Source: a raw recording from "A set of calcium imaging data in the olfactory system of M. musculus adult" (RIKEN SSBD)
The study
In vivo two-photon GCaMP imaging at several levels of the adult mouse olfactory system, comparing activity during nasal airflow (natural breathing, artificial sniffing or continuous flow) and during odors at several dilutions.

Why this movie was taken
It is one trial of a concentration series that also includes blank, butyric acid and 'Hex' trials. The odor here is butyric acid 1:2700 (read from the file label). The mouse is tracheotomized, with artificial sniffing, one cycle per 0.6 s (inferred). The signal is GCaMP3 (brighter when calcium rises) in mitral/tufted cells of the olfactory bulb, thought to be their dendrites in glomeruli (inferred). Both panels show the same 509 x 24 µm strip, 0.66 µm per pixel, enlarged 3x. Top: gray fluorescence, fixed contrast, lightly smoothed. Bottom: dF/F against the mean of 48-53 s, 4 µm blur: black no change, red +30%, yellow +80%, white +150% or more, blue -25%, cyan -50%. 207 frames, 0.106 s apart, each the mean of 3 scans, cover 48.0-69.8 s of a 73 s recording. Stimulus times were not recorded; odor onset near 55 s is inferred from other trials, and odor end is unknown. Motion, bleaching and detector offset are uncorrected.

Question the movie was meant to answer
Does fluorescence in this strip change during the trial, and if so where, when, in which direction, and with any relation to the sniff cycle?

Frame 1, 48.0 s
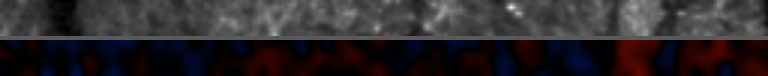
Mitral and tufted cells, the output neurons of the olfactory bulb, are probably being imaged here through their apical dendrites. Each cell usually sends one such tuft into a single glomerulus [PMC2727791], where axons of sensory neurons sharing one odorant receptor release glutamate onto it. Periglomerular and short-axon cells shape that input, so a glomerulus can be excited or suppressed. Calcium enters the dendrites with synaptic drive and spikes, and GCaMP3 reports it with a lag. In other work, rodent sensory neurons pass on mechanical as well as chemical stimuli [PMC12506969], so artificial sniffing alone can pace glomeruli before dilute butyric acid adds chemical drive.

At this point, before the inferred odor onset, the tissue is near rest. The mottled neuropil looks like dendritic tufts, and the dark gaps between are probably vessels or unlabelled tissue. Most of it lies within a few percent of its own mean. The clearest exception is a compact, bright patch about 30 µm wide, flanked by dark gaps, which sits only about 8–10% above its average. It may be a glomerulus caught at a high point of its sniff-driven cycle, but spontaneous activity or slight tissue movement could also explain it; only repetition every 0.6 s would support sniff coupling.

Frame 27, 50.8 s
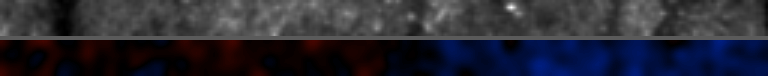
Several glomeruli are already following a rhythm of about 0.6 s, with no sustained response before the inferred odor onset. In the compact patch, calcium signal crests at 48.6, 49.3, 49.8 and 50.4 s and sinks between, swinging only about 5–10% either side of its average. The neuropil beyond the patch and the large unit between it and the mid-strip gap swing with it, and both share the low here, about 6–8% below average. The outermost tissue at the far end has the same rhythm but crests roughly 0.1–0.2 s later, so glomeruli differ in phase. The tissue just across the gap stays within a few percent of rest without a clear cycle.

The simplest reading is that each artificial sniff drives glutamate release in some glomeruli, with calcium clearing between sniffs, while others are weakly airflow-sensitive. In other work, airflow paces bulb output cells in a glomerulus-specific way [PMC12506969]. The sniff timing itself is inferred. Structures shift sideways by less than half a micrometre and not with the rhythm, although small focal movement cannot be excluded.

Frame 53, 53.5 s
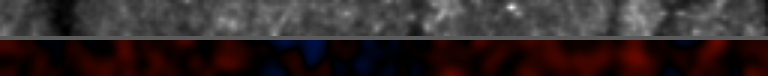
The mitral and tufted cell dendrites keep cycling around rest, with no lasting rise or fall before the inferred odor onset. The compact patch crests on every cycle, at 51.1, 51.6, 52.2, 52.9 and 53.5 s, reaching about +7–11%, and falls to about 2–7% below average between. The neuropil beyond it keeps step, and the large unit follows closely, with its largest crest of about +10–12% at 52.2–52.3 s. Repeated, reversible swings like these suggest shared rhythmic input, probably airflow-driven glutamate release, with calcium clearing in between.

Across the mid-strip gap the tissue again lacks a clear cycle. One narrow zone at the near side of the far end rises from slightly below average at 51.2 s to about +7–9% at 51.6–51.7 s and stays up for a few frames; this is a brief, local event, probably spontaneous activity. The rhythm is the one expected from sniffing, but because each sniff was not recorded the link remains an inference. Breathing-related focal movement could contribute to shared dimming, though it would have to spare the tissue across the gap.

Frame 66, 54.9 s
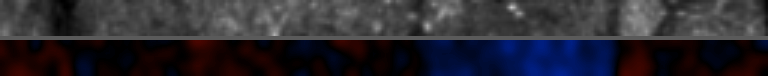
The dendrites are still cycling at the sniff-like interval, and the glomerular units now show that they sit at different phases of it. The compact patch crests at 53.5, 54.0 and 54.7 s, the last at about +15%, its largest so far, with lows at 53.8 and 54.3–54.4 s.

The neuropil between the mid-strip gap and the patch behaves as its own unit, about 130 µm wide and plausibly one large glomerulus. Its calcium signal is now about 6–9% below average while the patch is still about 4% above. This is not independence: the unit reached the same depth in its lows at 53.8 and 54.4 s, and over the whole pre-odor period it follows the patch by about 0.05 s. Different receptor input, mitral versus tufted composition or inhibition by periglomerular cells could set such an offset.

The swings are small and smooth, so a fall over about 0.2–0.3 s need not outrun GCaMP3. Because this neuropil returned to baseline at 54.6–54.7 s, its present low is the ordinary trough of its cycle, not odor suppression.

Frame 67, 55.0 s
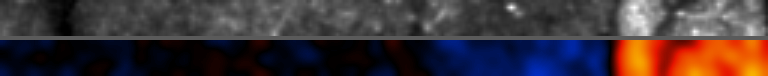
The mitral and tufted cell dendrites in the compact patch and in the neuropil just beyond it have switched on together, probably the first response to butyric acid. Within one 0.1 s frame, calcium signal jumps from about baseline or slightly above to roughly 40–60% above average, several times any earlier sniff-paced crest. The same structures brighten in place and the rise stops sharply at the gap beside the patch, so focal movement is an unlikely cause. Nor is it airflow alone: in a trial of this strip without odor, the same two areas first rise later, and only to about +15–30%. An abrupt, shared rise fits a synchronized volley of glutamate from sensory neurons as odor arrives on a sniff, driving dendritic depolarization and spikes. The two areas, parted by a narrow dimmer line, may be neighbouring glomeruli or one crossed by a vessel.

The adjoining large unit stays about 8–11% low and the tissue across the mid-strip gap stays near baseline, so recruitment is selective. That low matches the trough of its pre-odor cycle, so lateral inhibition is possible but not shown.

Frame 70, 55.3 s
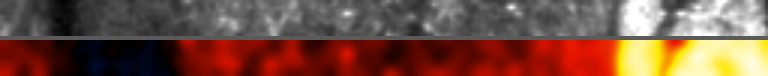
The strongly driven dendrites, those in the compact patch and the neuropil beyond it, keep accumulating calcium while most other glomerular tissue joins weakly and later. GCaMP3 signal in these dendrites passes about +85–90% by 55.1 s, then climbs more slowly to about +110% in the patch and +120% beyond it. That slowing may mean the glutamate volley is waning, though indicator lag blurs the timing.

The large unit climbs from about −10% to +15–25%, passing baseline at 55.1–55.2 s, so its low at 55.0 s was a transient trough, not lasting odor suppression. Tissue across the mid-strip gap reaches about +13–18% by 55.3 s. At the far end, the near side and the outermost part reach about +15–20%, while the broad region between stays at baseline. This patchiness argues against a uniform brightness artifact.

The weaker rise lands 0.6 s after the previous crest, but it is not just another airflow pulse. With air alone, the large unit rises about half as far, and the tissue across the gap and the outermost part hardly at all, so weak odor drive probably adds to it. The strong glomeruli lead by about 0.2 s; in other work, glutamate onset after inhalation varies between glomeruli [PMC8059884]. Scattered light may add to the rise bordering the patch.

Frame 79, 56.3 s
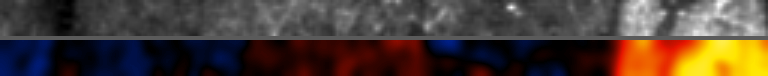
The strongly driven dendrites have passed their first calcium peak and are now partly recovering, while the weaker glomeruli return toward rest. GCaMP3 signal tops out near +110% in the compact patch at 55.3–55.5 s and near +130% in the neuropil beyond it at 55.5 s, eases to about +90–95% by 55.8 s, nearly levels off until 56.0 s, then falls again. The pause coincides with a second rise of about 10–17% in the large unit and across the mid-strip gap at 55.8–56.0 s, about 0.6 s after the last, so another sniff probably slowed the decay without matching the first volley. Receptor adaptation or presynaptic inhibition of sensory axon terminals could explain this; in other work, glutamate input often weakens over successive odor inhalations [PMC8059884]. Odor removal is unlikely so soon, because a Hex trial in this strip holds its response until about 61 s.

The patch is now near +45%, its neighbour still about +75%. Their different decay favours two glomeruli over one crossed by a vessel, though not conclusively.

The large unit is back near baseline, while tissue just across the mid-strip gap stays about 5–10% high. The far end misses the second rise: its outermost part is about 7% low and the rest about 3% low, so weak glomeruli do not follow every sniff alike.

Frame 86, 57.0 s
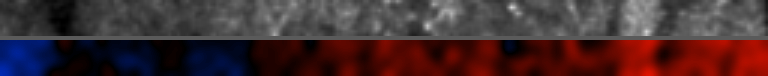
The strongly driven dendrites are clearing most of their remaining calcium, and later sniffs no longer restart them. GCaMP3 signal beyond the patch falls fast, from about +75% to +40% by 56.5 s, then slows near +30% until 56.9 s. The patch declines more gently, from about +45% through +35% at 56.6–56.8 s, and both reach roughly +20% by 57.0 s. This convergence weakens my decay argument for two glomeruli: their offset may be only a delay. The line between them falls to about +9%, so its earlier signal was probably partly scattered light.

The large adjoining unit still cycles, high at 56.5 s, slightly low at 56.8 s and high again at 57.0 s, close to the inferred sniff rhythm. Airflow drive therefore probably continues while odor-evoked drive wanes. Adaptation or presynaptic inhibition is more likely than odor removal, since a Hex trial in this strip keeps its response for about four more seconds.

Tissue just across the mid-strip gap stays about 5–15% high. Of the far end, only the outermost part is clearly lowered, by about 5–11%, and it stays so through both rises; the rest is within about 5% of baseline. Weak inhibition of that outer part is possible. A similar dip follows butyric acid at 1:8100 but not air alone, which makes drift less likely.

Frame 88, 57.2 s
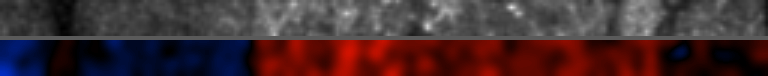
The mitral and tufted cell dendrites are splitting again, this time with the weakly driven glomeruli on top. In the large unit, calcium signal rises to about +15–17% by 57.1 s and then eases slightly. Tissue just across the mid-strip gap climbs from about +5–8% to roughly +15% by 57.2 s. This comes about 0.6 s after the 56.5–56.6 s high, so another airflow-driven glutamate volley probably reached both.

Beyond the compact patch, the dendrites do the opposite, falling from about +18% to near baseline in 0.2 s, while the patch eases from about +20% to +12%. The convergence at 57.0 s was therefore only momentary, and a mere delay explains this less well than two separately driven glomeruli. Their tuning supports this: in a Hex trial of the same strip the patch rises to about +50% and its neighbour hardly at all. The fall is brisk for GCaMP3 clearance, so inhibition may add to it.

The far end stays slightly low, about 8% in its outermost part and 3–5% elsewhere, and does not join. Its abrupt border with the rising tissue suggests a glomerular boundary.

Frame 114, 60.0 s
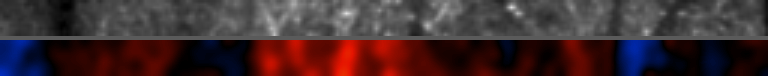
The activity has reversed between glomeruli: the dendrites that butyric acid drove hardest sink below rest, while tissue just across the mid-strip gap becomes the most active. In the compact patch, calcium signal falls from about +12% to below baseline by 57.9 s and to about −10% by 58.6 s, with its sniff ripple much weakened. The neuropil beyond it also dips, to about −5 to −10%, but keeps rippling and touches baseline at 60.0 s. The same undershoot follows butyric acid at 1:8100 and is absent with air alone, so drift is unlikely. Sensory adaptation fits, because it would also remove airflow drive; in other work, suppressed mitral and tufted cell calcium usually accompanies suppressed glutamate input [PMC8059884]. Inhibition by periglomerular cells remains possible.

Tissue across the gap rises in sniff-like steps, cresting at 57.8, 58.3, 58.9 and 59.5 s, the last at about +28%, with troughs of about +5–15%. The large unit ripples more weakly with it. A similar rise follows butyric acid at 1:8100 but not air, so delayed odor input or release from inhibition is plausible. An oblique dendrite stands out from 58.9 s; focal movement may add locally, but structure in the large unit does not change.

Much of the far end recovers to about +7%, while its outermost part stays about 8% low.

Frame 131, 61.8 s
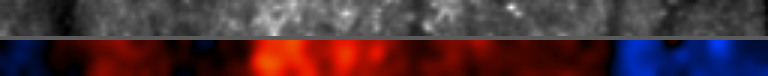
The mitral and tufted cell dendrites just across the mid-strip gap now hold a sustained elevation with a clear sniff-like ripple on top. Their calcium signal peaks at 60.1, 60.7 and 61.2 s at about +26–34%, sinks to about +13–20% between, and is climbing again at 61.8 s, to about +40% beside the far-end border. The elevation ends sharply at both edges, and a weaker one follows butyric acid at 1:8100 but not air, so a glomerulus-specific late drive, perhaps delayed odor input or release from inhibition, is plausible.

The large unit and much of the far end rise and fall with it at 0.6 s spacing, supporting continued airflow-driven glutamate release.

The compact patch deepens from about −10% to −18%, with only a faint ripple. The neuropil beyond it is not steadily held down: it swings between about −10% and +5%, cresting at 60.5 and 61.2 s, and then misses the crest expected at 61.8 s. That moment probably matters. In other trials of this strip, the Hex response and the raised pulses during air alone both end at about 61.3–61.6 s, so the stimulus flow probably stops then here too. Losing it may remove the last drive to this neuropil, leaving it as depressed as the patch, though the stimulus time was not recorded.

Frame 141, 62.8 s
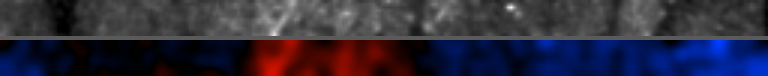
The late-active glomerular tissue just across the mid-strip gap goes through two more sniff-like cycles without yet losing its elevation. Calcium signal there peaks at 61.9 and 62.5 s, at about +25–39% on average and near +50% in its brightest spots, and sinks to about +11–18% at 62.2 s and +10–17% now. These troughs are little different from those since 60 s, so the sustained drive has not clearly waned. The large unit and much of the far end ripple with it more weakly and end about 5–8% below or near baseline. The 0.6 s between peaks supports continued airflow-driven glutamate release.

An oblique dendrite stands out from 62.3 s. The same process also brightens late in the butyric acid 1:8100 trial, so calcium in that dendrite probably contributes, although slight focal movement could exaggerate it.

The two areas driven first now lack effective airflow input. The neuropil beyond the compact patch has lost its ripple and lies flat at about −12 to −15%, and the patch lies at about −15 to −18%. With sniffs still pacing their neighbours, a local loss of drive is the likelier reading, through receptor adaptation or inhibition. The patch then edges up to about −9% as the others fall, so its low looks partly reversible.

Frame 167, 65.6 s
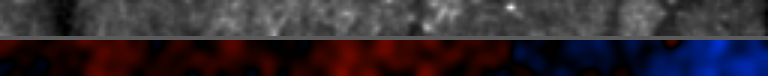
Two recoveries cross here: the late-active tissue across the mid-strip gap loses its drive while the compact patch regains its sniff pulses. Across the gap, calcium signal still ripples every 0.6 s, but its crests step down from about +20–29% at 63.1 s to +12–14% at 64.2 s, a brief +11–18% at 64.7–64.9 s and about +10% at 65.5 s. This probably reflects fading glutamate release or returning inhibition. The oblique dendrite also dims after 63.2 s, which focal movement could exaggerate locally.

In the patch, crests grow with almost every cycle, from about −7% at 64.1 s to +3% at 64.7 s and +12% at 65.3 s, with a dip to −11% at 65.1 s and a slight fall just below baseline now. Growing pulses rather than a simple upward drift suggest that each airflow volley is becoming effective again, as adaptation or inhibition eases. The neuropil beyond remains about 10–16% low with almost no ripple, so the two probably belong to different glomeruli that recover separately.

The large unit keeps its own cycle, cresting at 64.3, 64.9 and 65.4 s, about 0.1–0.2 s after the patch. At 65.6 s its half beside the patch is slightly lower, but both halves rise and fall together throughout, so one glomerulus is the better reading.

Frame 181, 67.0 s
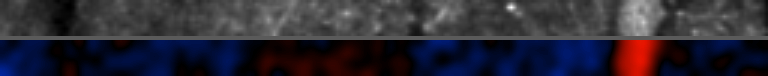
The mitral and tufted cell dendrites in the compact patch have regained strong, brief calcium pulses, while the late drive across the mid-strip gap nearly fades. The patch crests at about +19% at 65.9 s and +24% at 66.5 s, returns to about zero or slightly below in the troughs at 66.2–66.3 and 66.9 s, and is near +24% again now. The 0.6 s spacing matches the rhythm before odor, so airflow-driven glutamate input is probably exciting it again. These pulses already exceed its pre-odor crests of about +3–15%, so recovery is turning into enhanced responsiveness. The same growth follows butyric acid at 1:8100 at the same time and is absent with air alone, which ties it to the odor response rather than to focal movement.

The large unit swings only between about +9% and −9% and is in its trough now, so the strong pulses are specific to the patch. The neuropil beyond it is also resuming its cycle: from about −13%, it crests at about −4% at 66.0 s and slightly above baseline at 66.7 s. Its restart lags the patch by about 2 s, which fits a separately recovering glomerulus.

Tissue just across the gap is within a few percent of baseline, and the far end is slightly low.

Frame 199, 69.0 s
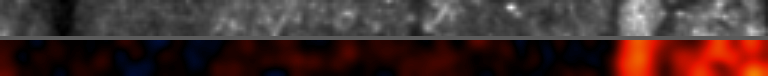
The two glomerular areas that butyric acid drove hardest are pulsing again on every sniff-like cycle, and the neuropil beyond the compact patch is recovering later than the patch. In the patch, dendritic calcium signal peaks at 67.2, 67.7, 68.2–68.4 and 68.9 s, rising from about +26% to +42%, and falls to about 0 to +5% in between. The neighbour grows more steadily, from about +9% to +19%, +26% and +29%, so my view that the strong pulses are specific to the patch no longer holds. It also peaks about 0.1 s after the patch on each pulse, whereas before odor the two were almost in step. Staggered recovery and this new lag both fit two glomeruli regaining responsiveness separately, probably as adaptation or inhibition eases.

The 0.6 s spacing supports airflow-driven glutamate release. The pulses are far above the patch's +3–15% crests before odor, so the circuit has overshot its starting state rather than merely recovered. Other trials suggest the stimulus ended near 61.5 s, making a fresh odor response unlikely, though lingering odor is possible. The large unit and the tissue across the mid-strip gap stay within about 10% of baseline, which argues against a strip-wide artifact.

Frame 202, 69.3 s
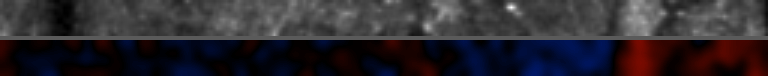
The mitral and tufted cell dendrites in the two glomerular areas that butyric acid drove hardest are clearing calcium between sniffs. GCaMP3 signal falls from about +37% to +12% in the compact patch, which levels off in the last frame, and from about +29% to +6% in the neuropil beyond it. This 0.3 s decline, without a rebound, is roughly half a 0.6 s sniff cycle. It is fast but plausible for indicator decay once glutamate release stops.

The weakly driven tissue crests later: the large unit reaches about +4–8% at 69.1 s, as the patch already falls. It then drops to about −2 to −6%, lowest in the half beside the patch. Its swing is the same size as before odor, so this is ordinary sniff-cycle behaviour rather than odor suppression. The airflow drive to this glomerulus therefore seems unchanged, while that to the two strongly driven areas is enhanced, which places the change in those glomeruli or their sensory input rather than in the sniff itself.

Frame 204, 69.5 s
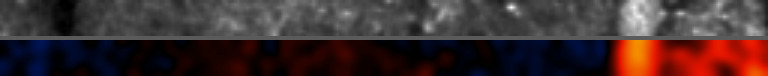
The dendrites in the two areas that responded most to butyric acid are taking up calcium again on the next cycle, with the compact patch first. Its GCaMP3 signal jumps from about +12% to +40% in 0.1 s, then creeps to about +46%. The neuropil beyond stays near +6% through that jump, then rises to about +25% one frame later. This is the same 0.1 s lead the patch has shown on its pulses since about 67 s, and it was almost absent before odor. Earlier-arriving or stronger glutamate input to the patch could explain it, which again favours two glomeruli.

The return about 0.6 s after the last peak fits the inferred sniff cycle. A single focal shift would be expected to affect both areas at once, so calcium entry is the better reading. The patch is about three times its highest pre-odor crest, perhaps from rebound excitability after suppression or from residual odor. The rebound is not simply odor left over in proportion to dose: at 1:300 the patch pulses are no larger and the neighbour's are smaller, although stronger adaptation at that dose could mask it.

The large unit only recovers toward baseline, so strong drive remains selective.

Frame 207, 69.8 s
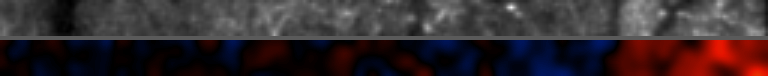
The mitral and tufted cell dendrites in the two strongly driven areas complete another pulse, and the compact patch leads on the way down as it did on the way up. Its GCaMP3 signal falls from about +46% to +36% at 69.6 s, +25% at 69.7 s and +11% now. The neuropil beyond still rises, to about +42% at 69.6 s, its highest since the odor response, and keeps roughly +19%. This 0.1 s lag on both flanks supports two glomeruli with differently timed glutamate input.

The large unit and the tissue across the mid-strip gap crest weakly, at about +4–8%, at 69.6–69.7 s, after the patch, then slip to about baseline. Much of the strip falls together in this last frame because these units share the falling phase of the cycle; the drops are no larger than in earlier cycles.

The trial thus ends with selective, enhanced pulsing at the inferred sniff rhythm. Butyric acid at 1:8100 leaves the same two areas pulsing in the same way, whereas air alone leaves them within about 10% of rest, so this state is an after-effect of the odor response. Whether changed excitability or lingering odor sustains it cannot be told here.

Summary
Mitral and tufted cells probably extend dendritic tufts into glomeruli, where sensory axons release glutamate and local interneurons can restrain them. GCaMP3 reports the resulting calcium entry with a lag. From 48.0 to 54.9 s, the compact patch, its neighbour, the large unit and the outermost tissue swing about 5–10% around rest every 0.6 s, probably paced by airflow and with small phase differences. At 55.0 s, the compact patch and the neuropil beyond it switched on abruptly, reaching about +110% and +130% by 55.3–55.5 s. The adjoining large unit and most other tissue joined about 0.2 s later and weakly. The strong signal decayed in steps to about +20% by 57.0 s, although other trials suggest the stimulus lasted until about 61.5 s. Both areas then sank about 10–18% below rest and largely lost even their airflow ripple: the patch until about 64 s, its neighbour, after rippling until 61.2 s, until about 66 s. Meanwhile, tissue across the mid-strip gap rose in sniff-like steps to about +28% at 59.5 s and +25–40% at 61.9–62.5 s, then faded by 65–67 s. Pulses returned in the patch from 64 s and in its neighbour from 66 s, and grew to about +46% and +42% at the end, well above pre-odor crests.

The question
Yes. Fluorescence changes clearly, in specific places and in both directions. The 55.0 s frame shows the selective rise in the patch and the neuropil beyond it; 60.0 s shows the patch low while tissue across the mid-strip gap is raised; 67.0 s shows the patch pulsing almost alone; 69.8 s shows both strong areas still raised. The relation to sniffing is strong but indirect: a rhythm of about 0.6 s runs through the whole trial, also without odor, and structures do not shift sideways with it, but sniffs were not recorded. Air alone in the same strip raises the two strong areas only to about +15–35% and lacks the undershoot, the late rise and the final pulses; butyric acid at 1:8100 repeats all of them. Butyric acid is therefore the likely cause, within single trials from one mouse. Focal movement could still alter small changes.

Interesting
1. Late activity across the mid-strip gap (about 58–65 s) overlaps the low phase of the patch. It could mean delayed odor input or release from lateral inhibition. It recurs at 1:8100, is larger at 1:300 and is absent with air, so confidence is high that it is real and low on cause. Imaging glutamate release alongside calcium, then local GABA-receptor block, would test this.

2. The patch and its neighbour probably form two glomeruli. They are almost in step before odor, but the patch recovers about 2 s earlier and then leads by 0.1 s on each pulse; a Hex trial raises the patch to about +50% and its neighbour to at most +14%. Confidence is moderate to high. Anatomical glomerular outlines and a wider odor panel would settle it.

3. Airflow pulses disappear from the strongly driven glomeruli after their response, then return two to three times larger, while the large unit's ripple is unchanged. This could reflect adaptation of sensory neurons followed by rebound, presynaptic inhibition that lifts, or lingering odor. In other work, habituation after a long odor pulse was mostly peripheral [PMC4585128]. Confidence is high in the pattern and low on cause. Recording odor concentration and imaging calcium in sensory axons would separate these.

